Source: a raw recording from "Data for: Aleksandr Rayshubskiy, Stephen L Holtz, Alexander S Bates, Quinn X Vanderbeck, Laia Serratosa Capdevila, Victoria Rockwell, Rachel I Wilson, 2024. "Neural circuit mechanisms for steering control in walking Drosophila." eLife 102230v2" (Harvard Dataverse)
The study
The paper concerns neural control of steering in walking Drosophila. This part of the deposit holds 177 volumetric two-photon trials of the central complex, from four experimental and four control flies. From file labels, the experiment is inferred to be puffing a substance (presumably ATP) to activate P-EN1 neurons through the ATP-gated channel P2X2 while imaging E-PG compass neurons; controls lack the P-EN1 driver.

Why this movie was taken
It is one experimental trial of many, not chosen for its content. The living fly is inferred to be tethered on a ball; walking is not shown. Top: green, inferred GCaMP6f in E-PG neurons (calcium); magenta, red detector, source unknown. Bottom: green dF/F of the same field, black-red-yellow-white for 0 to 2.3; F is each pixel's 20th percentile. 250 frames, 0.242 s each, 0 to 60.5 s. Inferred puffs at 5.4, 15.8, 28.0, 39.9 and 56.4 s; substance, dose and site unrecorded. Each frame averages 3 volumes of 16 planes, so depths overlap; smoothed, no motion correction, so movement can alter dF/F. Neuropil not named (possibly the ellipsoid body, oblique); orientation and scale unknown.

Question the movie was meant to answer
Does the level or location of the green calcium signal change over the trial, and is any change related in time to the puffs?

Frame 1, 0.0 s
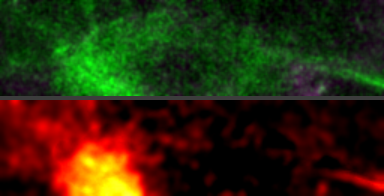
The E-PG compass neurons are holding their activity in one sector of the neuropil before any puff has arrived. Their GCaMP signal is concentrated in one limb of an arch around a dimmer centre, probably part of the ellipsoid body seen obliquely. There dF/F is roughly 1.5 to 1.8, while most of the opposite limb stays near its baseline. Because baseline is each pixel's own 20th percentile, this contrast is not just dense labelling: the same sector must be much quieter at other times in the trial. The patch runs off the field's edge, so its full extent is unknown. A thin process beyond the opposite limb, perhaps a neurite bundle, is also modestly raised.

In other work, E-PG neurons tile the ellipsoid body and, through recurrent excitation and broad inhibition, sustain a single bump of activity whose position tracks heading. P-EN1 neurons receive heading and turning signals and feed back to E-PG neurons at an offset, pushing the bump around as the fly turns. Here ATP puffs presumably will open P2X2 channels and depolarise P-EN1 cells, testing whether that drive moves or reshapes the bump. This patch probably is the bump, but one frame cannot show whether it is stable or moving.

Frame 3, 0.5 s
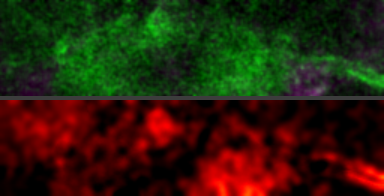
The E-PG bump leaves the first limb for the crown within a quarter of a second, and activity then also appears in the opposite limb, well before the first puff, so the circuit can move it without the experimental P-EN1 drive. GCaMP signal in the first limb collapses while the crown rises to a dF/F near 1, which fits a bump sweeping through neighbouring sectors. At 0.5 s the opposite limb reaches about 0.8 to 1.1 while a smaller crown patch lingers. Little activity joins these two places, so the second step could be a continued fast sweep blurred by averaging, or a brief second patch competing with the crown.

In other work, natural P-EN activity shifts the bump when a fly turns (PMC5440168); a fast turn is probably the cause here, but walking is not shown. The crown patch may be leftover calcium, since GCaMP6f decays over hundreds of milliseconds. The thin process shows a second strand as the opposite limb becomes active, probably other E-PG neurites carrying calcium. The brain hardly moves, so movement does not explain the transfer.

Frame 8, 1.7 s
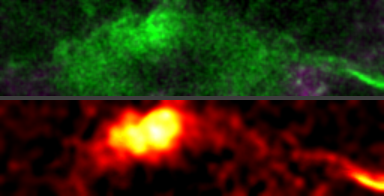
The E-PG bump settles at the crown and strengthens there, still well before the first puff, so the compass network is doing this without the experimental P-EN1 drive. The opposite limb fades within about half a second while crown GCaMP rises, dips at 1.2 s, then climbs steeply to a dF/F above 2, with a shoulder extending toward the first limb. Leftover calcium would only decay, so the crown patch I thought might be residue was, or became, active again.

One strong sector with quiet limbs fits recurrent excitation sharpening a bump while broad inhibition silences competitors. The fly has probably turned partway back or slowed, letting calcium build in one place, but walking is not shown. The thin process changes with the bump: two faint strands while the opposite limb is active, then one bright strand as the crown takes over. It probably bundles neurites of E-PG cells serving different sectors. The brain stays nearly still, so these changes and the rise at the crown are calcium rather than displacement.

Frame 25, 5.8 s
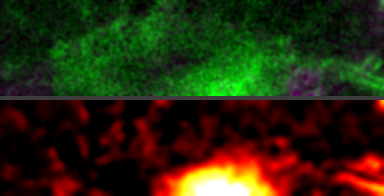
The E-PG bump relocates from the crown to the base of the opposite limb between 5.3 and 5.8 s, straddling the inferred puff at 5.4 s. Until 4.4 s the network held the bump at the crown, wobbling slightly, as expected if heading was nearly steady. Crown GCaMP then weakened and slid toward the first limb by 5.1 to 5.3 s, before the puff, so that decline cannot be its effect. The new patch appears only after the puff: at 5.6 s it coexists with the fading crown while the arc between them stays quiet, and by 5.8 s it exceeds dF/F 2 and the crown is near baseline. This is a jump rather than a sweep, and in the opposite direction to the earlier slide.

The timing fits P2X2-driven P-EN1 cells exciting a particular group of E-PG neurons, whose rise recruits inhibition that silences the crown. A natural turn is less likely to produce two separate patches, but remains possible. The thin process grows a second strand and a small loop together with the new patch, probably neurites of the newly active cells. The brain moves noticeably at 3.4 and 4.4 to 4.8 s but is steady through the relocation, so movement does not explain it. Later puffs will test repeatability.

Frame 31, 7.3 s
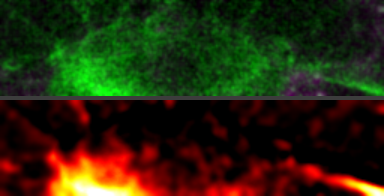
The E-PG network first holds the bump at the base of the opposite limb for about 0.8 s after its relocation, then transfers it to the base of the first limb. GCaMP signal in the opposite limb strengthens through 6.3 s and weakens slightly by 6.6 s. At 6.8 s it falls sharply as a weak band spreads along the cut-off edge toward the first limb. By 7.3 s the first limb peaks above dF/F 2, and the opposite limb is nearly quiet.

The crown stays near baseline throughout, so the bump did not retrace its route over the arch. It probably swept through ring sectors outside the field, though a jump blurred by averaging would also show both limbs active. The transfer starts over a second after the puff and does not restore the crown position; fading P-EN1 drive or a turn, perhaps compensatory, could cause it. A looped process beside the opposite limb brightens and fades with the bump there, consistent with active E-PG neurites.

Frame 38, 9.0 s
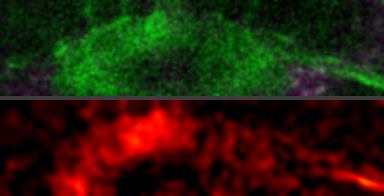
The E-PG bump climbs from the base of the first limb to the crown over about 1.5 s, weakening as it goes. The limb base still dominates at 7.5 s; by 7.8 s activity extends up the limb, and by 8.7 s it forms a band reaching the crown. At 9.0 s the crown leads, but at a dF/F of only about 0.8 to 1, with a small remnant at the base. This graded spread through adjoining sectors looks like a sweep rather than a jump.

I noted earlier that the crown position was not restored; it now approximately is, 3.6 s after the puff, by a route that would complete a circuit if the intervening moves were also sweeps. That could be one continued turn or a recovery from P-EN1 drive; without walking data these cannot be separated. The lower, broader profile may mean weaker E-PG firing, or slow GCaMP decay and frame averaging smearing a moving bump. The thin process fades too, though its neighbouring limb was already quiet, so its signal probably reflects E-PG cells serving other sectors.

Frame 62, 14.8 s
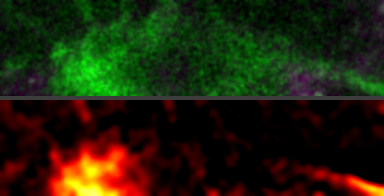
The E-PG bump swings back and forth along the arc between the crown and the base of the first limb, 3.6 to 9.4 s after the first puff, and settles at the limb base before the second. Activity is split between these places at 10.0 s, and by 10.9 s it has concentrated at the crown, with dF/F near 2. It then spreads down the limb at 11.9 and 12.9 s. By 14.8 s the limb base is near 2 and the crown almost quiet, while the opposite limb stays low throughout.

The bump's return to the crown was therefore brief, not a stable recovery of its earlier position. Small left-right turns probably drive the wandering; lingering P-EN1 drive seems less likely this late, but walking is not shown. Broad, weaker profiles probably reflect a moving bump blurred by averaging.

The thin process is bright with the bump at either end, so it tracks neither position clearly; its visible shifts suggest that tissue movement contributes. The limb base is the starting point for the second puff.

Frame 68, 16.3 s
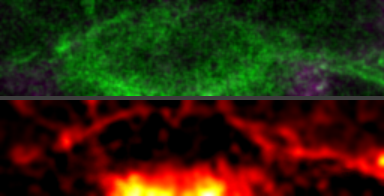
The E-PG signal leaves the first limb and appears in the ring sectors between the two limb bases within half a second of the second inferred puff, while the brain also shifts. Limb GCaMP peaks at 15.1 s and is already falling by 15.3 s, so its decline begins before the puff at 15.8 s. The lower sectors, however, stay quiet until the puff: by 16.0 s a weak band links the limb bases, and by 16.3 s it reaches about dF/F 2 at two peaks while the limb is nearly quiet.

P-EN1 drive could have excited these sectors, or a turn already under way could have carried the bump there. Between 15.5 and 16.0 s the brain moves by nearly a tenth of the field's height and then holds, which lights the arch's outer rim as thin lines and brings a lower arc into view that closes the ring. Displacement therefore exposes neuropil and may inflate dF/F here, but the signal goes on rising once the brain is steady. The thin process also gains the second strand and loop seen after the first puff, probably neurites of the same active E-PG cells, so the same group seems to respond. The closed outline supports the ring anatomy inferred earlier.

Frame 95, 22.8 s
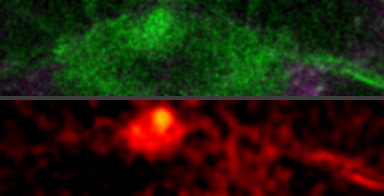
The E-PG network answers the second puff in two surges toward the opposite limb, then lets the bump wander. The lower-sector activity already leans to the opposite limb's base by 17.0 s, 1.2 s after the puff, where GCaMP reaches about dF/F 2.3. At 17.5 to 17.7 s it weakens and leads briefly at the first limb's base. From 18.0 to 19.0 s one strong bump sits in the opposite limb, above dF/F 2, while the first limb falls silent, as expected when recurrent excitation and broad inhibition let one sector win. The brain is nearly still then, so this bump is real activity. The first puff was followed by activity at the same base within 0.4 s, so a shared P-EN1 effect is plausible, though not established; the second surge could be renewed drive or a turn swinging the bump back.

The bump then weakens: opposite limb fading at 19.4 s, first limb near 1.2 at 20.4 s, weak split activity at 21.9 s, and crown at 22.8 s, near 1.3. Turning probably drives this, but walking is not shown. The rim outline returns from about 21 s as the brain shifts again without a puff, so the shift at the second puff need not have been caused by puff pressure.

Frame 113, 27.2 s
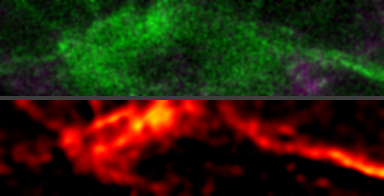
The E-PG network keeps returning its bump to the crown between the second and third puffs, then lets it lean toward the first limb just before the third. Crown GCaMP builds above dF/F 2 by 24.3 s, with a shoulder toward the opposite limb. At 25.0 s it drops to a weak band reaching down the first limb, but the crown is strong again by 25.8 s and stays above 2 to about 26.9 s. A brief turn and return, with recurrent excitation rebuilding the bump, would probably explain this; walking is not shown.

At 27.2 s the crown falls to about 1.3 to 1.5 while the first limb rises, so the bump leans away again, though the crown still leads. Rim lines outline the limb because the brain has moved since about 26 s without a puff. It holds that position through 27.2 s, so displacement draws the rim but does not explain the lean.

The main strand of the thin process largely brightens and dims with the crown here, so it may carry neurites of crown E-PG cells.

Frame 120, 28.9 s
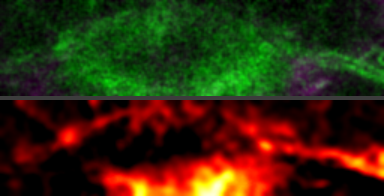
The E-PG network abandons a strong crown bump for the ring's lower sectors soon after the third puff, the clearest puff-related change so far. Crown GCaMP rebuilds to about dF/F 2.3 by 27.7 s and stays there through 28.4 s, so the lean at 27.2 s was brief and the bump was steady when the puff arrived. It falls to roughly 0.9 at 28.7 s and near baseline by 28.9 s, while activity appears at both limb bases, first-limb side leading, then peaks toward the opposite limb.

The limbs stay weak between the crown and the lower sites, so this looks more like a jump than a sweep. P2X2-driven P-EN1 cells probably excite lower-sector E-PG neurons, which recruit inhibition that silences the crown. All three puffs have now been followed by lower-sector activity, strengthening that reading, though a fast turn remains possible. The thin process again gains its second strand and loop, as after the first two puffs, so the same E-PG neurites seem to become active each time. The brain holds its position throughout, so displacement does not explain the transfer.

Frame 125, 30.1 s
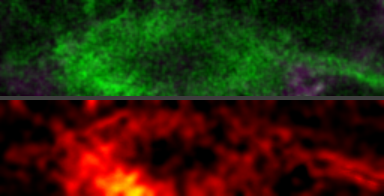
The E-PG network gathers its post-puff activity into one strong bump at the base of the opposite limb, then hands it to the base of the first limb. By 29.2 s opposite-limb GCaMP reaches about dF/F 2.3 while the first-limb site goes nearly quiet, as expected if inhibition lets one group win. The bump weakens by 29.6 s, both bases sit near 1 at 29.9 s, and at 30.1 s the first limb leads at roughly 1.4.

The first puff was followed by the same order, with the handover also about 1.5 to 2 s later and the crown quiet. Both times the bump began at the crown, so P-EN1 drive probably displaces it similarly from a similar start; its decay or a compensatory turn could explain the handover. Matching natural turns remain possible. The second strand of the thin process fades as the opposite limb does, as expected of neurites from those cells. Rim lines also fade by 30.1 s as the brain slips back, which may alter the final amplitudes, but the fall in the opposite limb starts while the brain is steady and the raw GCaMP signal also changes limbs.

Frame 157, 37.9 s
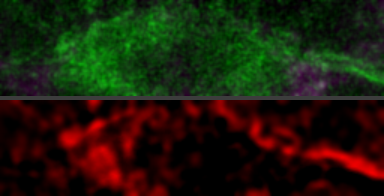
The E-PG network carries its bump from the base of the first limb back to the crown by about 31.8 s, 3.8 s after the third puff, then lets it wander between crown and first limb at a moderate level. GCaMP signal at the limb base fades by 31.3 s, before the crown reaches a dF/F near 1.6; it is still near 1.1 there at 32.8 s. The mid-limb leads at 34.0 s, activity stretches toward the crown at 35.2 s, and the crown leads again near 36.2 s before the mid-limb returns at about 37.3 s. These peaks stay near 1 to 1.4, and the patch of about 0.7 at 37.9 s is a drop within the last few tenths of a second. The opposite limb stays quiet apart from a faint flicker near 32.3 s.

The first puff was also followed by limb base, crown, then wandering, so any P-EN1 effect looks transient, with ordinary turning signals probably regaining control. In other work, bump amplitude rises with turning speed (PMC5440168), so gentle turning could give these lower peaks; walking is not shown. Rim lines show the brain held off its usual position for much of the time, yet the bump's wandering outlasts the shifts. The process stays bright as the crown fades, weakening its proposed crown link.

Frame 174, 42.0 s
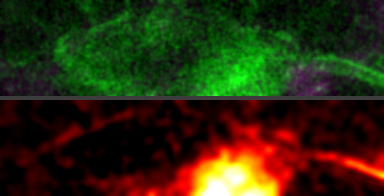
The E-PG network goes from almost no bump to a strong one in the ring's lower sectors after the fourth puff, then concentrates it in the opposite limb. Beforehand, from 38.6 s, activity is only a weak patch along the lower edge, with dF/F near 0.5 to 0.9, shifting from the opposite to the first limb's base. By 40.3 s the lower sectors are rising, and by 40.6 s, 0.7 s after the puff, GCaMP links both limb bases at about 2, strongest toward the opposite limb. This persists at 41.3 s, dips to about 1.3 to 1.5 at 41.6 to 41.8 s with both bases matched, then surges again: by 42.0 s the opposite limb exceeds 2.3 while the first limb is nearly quiet.

All four puffs have now been followed by activity at the opposite limb's base. It gains sole hold only after a second surge, about 2 s later, following the second and fourth puffs, which began near the first limb; after the crown starts it did so sooner. P-EN1 drive probably excites E-PG cells here, with inhibition sharpening the outcome; puff-startled walking could also raise amplitude. The forked process reappears, probably neurites of these cells. The brain shifts just before the puff but is nearly still during both surges, so they are real activity.

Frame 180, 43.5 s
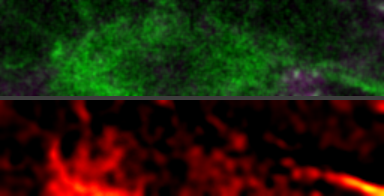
The E-PG network gives up its strong bump in the opposite limb and shifts weaker activity to the base of the first limb, about 3 s after the fourth puff. Opposite-limb GCaMP stays above dF/F 2 through 42.3 s, eases at 42.5 s, then drops to about 1 at 42.8 s as a patch appears in the lower sectors toward the first limb. By 43.5 s the first limb leads at roughly 1, while the crown stays quiet, so the bump probably travelled through the lower sectors.

All four puffs have now been followed by opposite-limb activity and then first-limb activity, though more slowly and weakly after the second. A waning P-EN1 drive that releases the bump, or a compensatory turn, could explain this order. The second strand of the thin process dims with the opposite limb, as expected of its neurites. The brain is still during the abrupt drop, which is therefore a real fall in E-PG calcium; it shifts only from about 43 s, when the rim outlines the first limb, so the final amplitudes are less certain.

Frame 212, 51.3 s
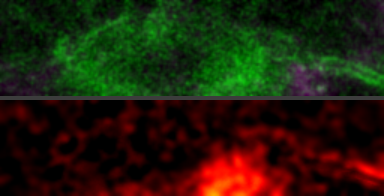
The E-PG network keeps its bump in and around the first limb for most of this interval, then moves it to the base of the opposite limb with no puff nearby. First-limb GCaMP first strengthens at 44.0 to 44.3 s to a dF/F near 1.6, spreading up the limb toward the crown, and falls below 1 by 45 s. It strengthens again to about 1.5 at 47.4 s, and weakens at 48.6 s with a faint extension toward the crown. By 50.1 s activity hugs the limb base, and by 51.3 s that limb is quiet while the opposite one reaches about 1.3.

The quiet crown suggests travel through the lower sectors, reversing the post-puff handover. An ordinary turn is probably responsible, more than 11 s after the fourth puff. Opposite-limb activity therefore is not specific to P-EN1 drive; the stronger evidence is its repeated timing after puffs.

After the first and third puffs the bump went on to the crown; here it only stretches partway at 44.2 s and then stays near the limb. The brain shifts modestly between about 46.5 and 48 s, so the size of the 47.4 s peak is less certain, but it is nearly still when the opposite limb takes over.

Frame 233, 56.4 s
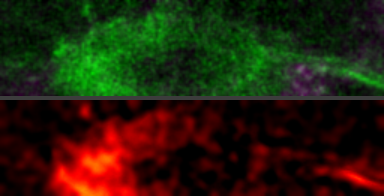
The E-PG network moves its bump from the opposite limb to the first limb before the fifth puff, so this transfer needs no new P-EN1 drive. Opposite-limb activity first comes in pulses: GCaMP dips by 51.8 s, recovers to a dF/F near 1.5 at 52.2 s, nearly vanishes at 53.0 s, leaving a weak band along the cut-off edge, and returns to about 1.3 to 1.5 at 53.7 to 53.9 s. At 53.2 s a faint patch sits in the lower sectors toward the first limb, so the bump probably slipped there briefly, as in a small turn and return. The brain is nearly still, so the pulses are not displacement.

By 54.7 s the opposite limb weakens and activity extends along the edge. At 55.4 s the first limb leads near 1, with a tail toward the crown, and by 56.4 s it reaches about 1.4 while the opposite limb is quiet. A larger turn probably drove this.

The same handover I attributed to waning P-EN1 drive or compensation therefore also happens long after a puff, weakening that sequence as a drug signature. The fifth puff meets a first-limb bump, so opposite-limb takeover should be delayed if the earlier pattern holds.

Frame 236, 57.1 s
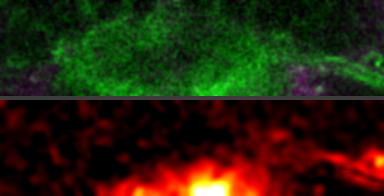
The E-PG network drops its first-limb bump and builds a much stronger one in the lower sectors toward the opposite limb, within 0.7 s of the fifth puff. The bump holds near dF/F 1.1 to 1.3 at 56.6 s. By 56.9 s it fades in place while the opposite limb's base rises to about 1, and by 57.1 s that side exceeds 2.3, with a weaker band reaching the first-limb base. Simultaneous fading and growth looks more like a jump than a sweep, though averaging could blur a fast sweep.

All five puffs have now been followed by lower-sector activity from different starting positions, which favours P-EN1 drive exciting particular E-PG cells and recruiting inhibition elsewhere. The earlier unprompted shift to this limb reached only about 1.3 to 1.5. The opposite side already leads here, so my predicted delay is not clearly supported. The process again forks and forms a loop, yet the brain is practically motionless, so the fork is calcium in neurites of the activated cells and the surge is not displacement. Puff-startled turning remains possible.

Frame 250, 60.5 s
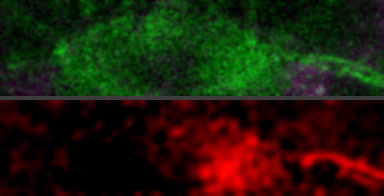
The E-PG network holds the puff-evoked bump in the lower sectors through 57.6 s, then hands weaker activity to the first limb before settling on the opposite one. At 57.8 s both bases are still near dF/F 2. By 58.3 s, 1.9 s after the puff, GCaMP has fallen to about 1.4 at the first limb's base, with less at the opposite base, and at 58.6 s the first limb clearly leads while the opposite one is weak. Both limbs then carry activity near 0.7 to 1 until about 59.3 s. From 59.5 s the first limb is quiet, and the opposite one reaches about 0.9 to 1.2 by the end.

The brief first-limb lead about 2 s after the puff repeats the handover that followed earlier puffs, though here it does not last. Waning P-EN1 drive probably leaves two weak groups competing until inhibition lets one win, though averaging of a swinging bump could look similar. The brain is nearly still throughout, so these changes are not displacement.

Across the trial, strong lower-sector activity follows all five puffs within a second, then fades over seconds. Because the bump also moves unprompted, attributing this to P-EN1 needs control flies and walking data.

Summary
E-PG neurons form a ring-shaped compass. In other work, recurrent excitation and broad inhibition sustain one activity bump that tracks heading, and P-EN input moves it (PMC5440168). Here the E-PG bump crosses from the first limb to the crown by 1.7 s and stays there, weakening, until the first puff. After the 5.4 s puff it jumps to the opposite limb's base (5.6 to 5.8 s), then moves to the first limb (7.3 s) and crown (9.0 s), before wandering. After the second puff, the lower sectors become active (16.3 s), leaning to the opposite limb (17.0 s), which holds a single bump from 18.0 to 19.0 s. The crown dominates again before the third puff, after which activity moves to the lower sectors (28.9 s), opposite limb (29.2 s), first limb (30.1 s) and crown (31.8 s). It wanders at moderate level until 37.7 s and is weak from 38.6 s. The fourth puff is followed by strong lower-sector activity (40.6 s), an opposite-limb bump (42.0 s) and first-limb activity (43.5 s). After unprompted moves, the fifth puff is followed by another lower-sector surge (57.1 s), a brief first-limb lead (58.6 s) and weak opposite-limb activity (60.5 s).

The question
Yes: E-PG calcium changes both level and location, and the changes are related to the puffs. Lower-sector activity rises after every puff and within 0.7 s (by 5.6, 16.0, 28.7, 40.3 and 56.9 s). The activity pattern just after the five puffs is alike (mean correlation 0.87) although the patterns just before are not (0.21), more alike than at nearly all shifted sets of times. Lower-sector signal then reaches at least twice its highest unprompted value. Another experimental fly shows the same convergence on one side of the ring (0.96), while two control trials do not (0.30 and 0.29, no better than shifted times). This favours P-EN1 drive, though these are single trials and walking is not shown. The bump also moves without puffs (0.5, 51.3 and 56.4 s), and the old bump was already fading before the first two puffs, but the new activity began after them. The brain moves by up to nearly a tenth of the field's height, notably around the second puff; the responses remain when this is corrected, and the fifth occurs with the brain still.

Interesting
1. Different starting positions converge on similar lower sectors, and old and new patches can coexist (5.6 and 56.9 s). The puff may excite a fixed subset of P-EN1 cells, setting a location by a jump rather than rotating the bump by a constant angle. I am fairly sure of convergence, less of the cause. Test by moving the puff site and relating start to end positions, with more driver-free controls.

2. Opposite-limb activity hands over to the first limb seconds after every puff, though only weakly after the second and briefly after the fifth, and the crown bump returns after the first and third. This could be waning drive or a compensatory turn that restores heading. I am unsure, since a similar handover occurs unprompted by 56.4 s. Test with walking traces and with visual feedback clamped.

3. The thin process beyond the opposite limb gains a second strand and a loop whenever the lower sectors are active, even when the brain is still. It is probably a bundle of neurites from different E-PG cells, so the same cells seem to answer every puff. I am fairly sure it is calcium, less sure of the cells' identity. Test by labelling single E-PG neurons.

4. The bump nearly vanishes before the fourth puff, then exceeds dF/F 2 afterward. P-EN1 drive may rescue a weak compass, or the puff may startle the fly into walking. I am fairly sure of the rise, not its cause. Test by comparing standing and walking flies and vehicle puffs.

